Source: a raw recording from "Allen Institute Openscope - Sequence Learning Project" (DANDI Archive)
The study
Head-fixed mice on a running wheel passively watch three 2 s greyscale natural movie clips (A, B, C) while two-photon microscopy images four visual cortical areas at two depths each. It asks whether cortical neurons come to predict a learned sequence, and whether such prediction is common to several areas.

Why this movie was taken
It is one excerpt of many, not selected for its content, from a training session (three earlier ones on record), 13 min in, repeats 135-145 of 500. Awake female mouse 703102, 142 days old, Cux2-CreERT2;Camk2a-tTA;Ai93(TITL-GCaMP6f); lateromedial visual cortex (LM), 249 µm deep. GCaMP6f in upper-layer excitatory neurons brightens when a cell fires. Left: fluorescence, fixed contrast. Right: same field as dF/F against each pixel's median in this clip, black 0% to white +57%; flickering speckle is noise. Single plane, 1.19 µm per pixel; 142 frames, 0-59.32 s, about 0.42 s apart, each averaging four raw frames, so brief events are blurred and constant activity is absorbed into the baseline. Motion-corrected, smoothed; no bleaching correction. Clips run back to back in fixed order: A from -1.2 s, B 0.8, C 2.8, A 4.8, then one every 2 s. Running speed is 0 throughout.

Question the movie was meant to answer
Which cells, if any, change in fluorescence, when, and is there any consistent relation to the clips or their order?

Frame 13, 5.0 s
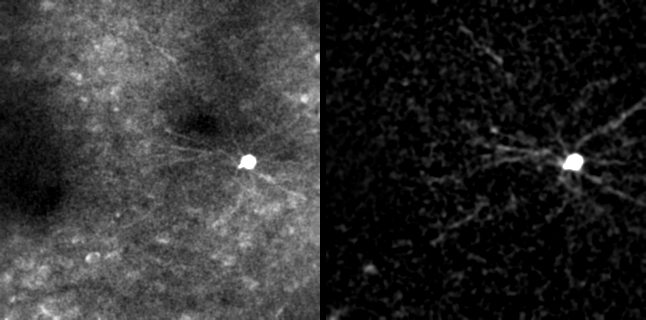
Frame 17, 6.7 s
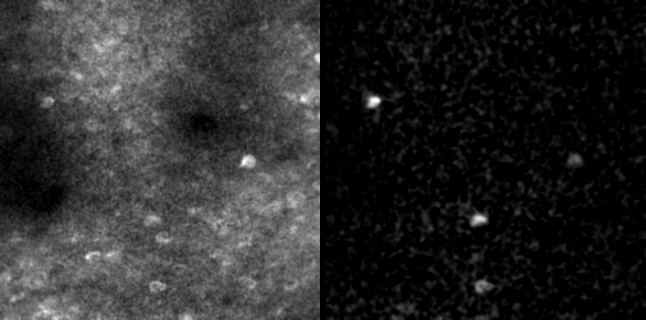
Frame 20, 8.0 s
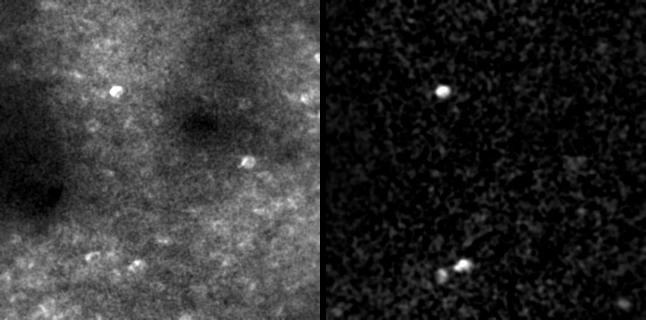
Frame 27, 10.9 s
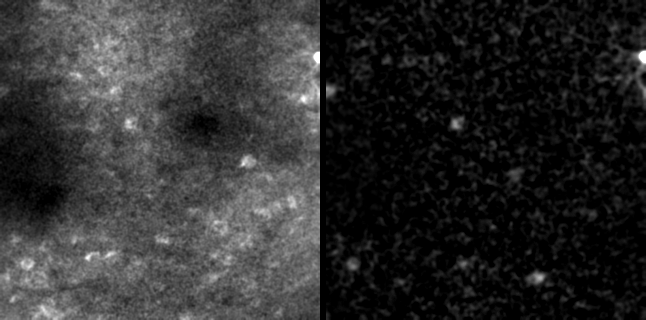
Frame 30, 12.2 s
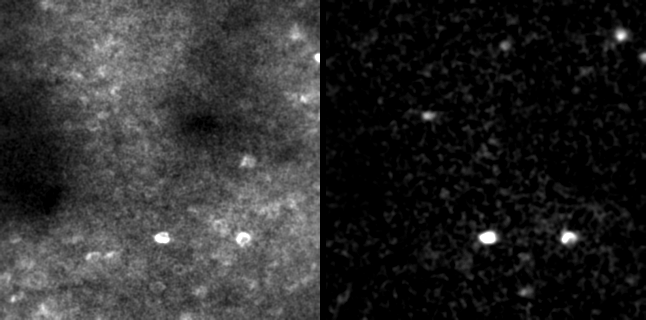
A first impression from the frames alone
One LM neuron marks the opening of clip B in nine of ten repeats, without clear adaptation. Seen: the soma rises 0.2-0.5 s after B begins in every B except the one from 36.9 s. Three rises are faint (1.3, 13.0, 19.4 s) and six are clear (7.2, 25.2, 31.1, 43.3, 49.2, 55.1 s). The clear rises are mostly the later ones, so the response does not fade over the minute. Known: upper-layer cells usually answer movies sparsely and unreliably, so this cell stands out from its neighbours. Inference: it may encode B's opening frames, the A-to-B change, or the learned arrival of B. Fixed order cannot separate these.

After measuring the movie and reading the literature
One spot marks clip B, even in random order
One small spot in a mouse's visual cortex, probably a single nerve cell, brightened just after one film clip began in nine of ten showings, and a week later what is probably the same cell answered that clip in four of five showings in random order, so the learned order does not seem to be needed.

Limits first. No pre-training session or full 500-repeat trace was available, so whether training shaped this response is untested. The next-day movie goes against a steady response: the spot answers the first three of ten B and then stops. The matching of the cell across days is inferred.

What is seen: a small spot, probably a cell body, below and to the right of the brightest soma brightens 0.2-0.55 s after clip B begins in nine of ten repeats. Two of these are borderline under a stricter baseline, which leaves eight. None of 19 other clip onsets drives it, and it is silent otherwise. It is the only one of 194 regions this regular, and 200 shuffles never matched it. The field brightens slightly after B too, but far less, and removing that leaves the effect. Projection is not involved, since this is a single plane. Averaging four raw frames blurs timing but cannot create locking to one clip; the per-pixel median baseline is the same for all clips, and the raw left panel shows the same rises (r=0.97). The one-minute excerpt was not chosen for this cell, but the cell was chosen for its regularity, so 9 of 10 may overstate its session-wide reliability, as the next day suggests.

The first reader rightly said fixed order cannot separate B's opening frames, the A-to-B change and learned arrival. The same mouse a week later saw random order. Registering anatomy predicts the cell's place, and there B evokes a rise in four of five showings (three with a larger ROI): after grey 1 of 1, A 2 of 2, C 1 of 2, against 0 of 24 other onsets. A whole-field search for B-only responses returns that place alone. There is no rise before B in fixed order. For this one cell, a sensory answer to something early in B is the simplest reading; the other two are disfavoured, on three non-A showings.

Of three B-locked cells followed, only this one clearly persisted, so nothing is claimed for LM at large. Other mice hold cells with equal or better locking, in AM and in a running mouse's V1. The nearest opened paper, PMC8397750, already describes V1 episodes fixed in time with variable gain. What is left as new is one LM example carried from fixed to random order. No paper of the dataset was found.

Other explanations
(1) A-to-B change detector: about 5%. Against: 2 of 3 B not preceded by A still drive it. For: one of two B after C fails (0.4 SD). Three presentations are few.
(2) Learned arrival of B: about 6%. Against: no pre-B rise, response when B is unpredictable. For: nothing measured; a training effect on response size is untested.
(3) Generic onset or luminance response: about 2%. Against: 0 of 24 other onsets. A luminance step particular to B counts as the best explanation.
(4) Field brightness, neuropil or movement: about 1%; the field rise is real but an order of magnitude too small.
(5) Chance after searching: under 1% for the main movie.
(6) Different cells on the different days: about 6%; then the random-order test fails and B's opening, the A-to-B change and learned arrival are again inseparable.
(7) Thick dendrite and not a soma: not excluded; no clear ring in the mean image, spot present at nominal 249, 261 and 279 um. Changes the label only.

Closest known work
Nearest: PMC8397750 (opened, passages): V1 cells answer repeated natural clips in sparse episodes fixed in time and variable in gain across weeks. Same behaviour; differs in area (V1, here LM) and in having no test of clip order.
PMC8397766 (opened, passages): many V1 neurons respond reliably to movies and event amplitudes drift between sessions.
PMC10849505 (opened, passages): ABCD training in V1 layer 2/3; element-selective cells, elevated activity on omission, no significant substitution error. Same question; differs in V1 and stimuli.
PMC10619982 (abstract only): cells firing in movie sub-segments, visual areas and hippocampus.
Left as new: one LM example carried from fixed to random order. No new kind of response.

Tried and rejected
Neighbours at (280,207) and (262,183): no consistent B locking. Unshifted coordinates in the random session: 0 of 5 B, expected from the field shift. Coarse ROI scan of the random session did not list the cell in its top six; the every-pixel scan did. Other B-locked cells of the main movie in the random session: (116,91) 2 of 5 B at a position chosen afterwards, (73,76) none, so persistence is not general even among the three followed. Lateral drift as the cause of the next-day drop-out: shifts 0.0 px, correlations 0.96-0.97; axial shift, state and adaptation remain open.

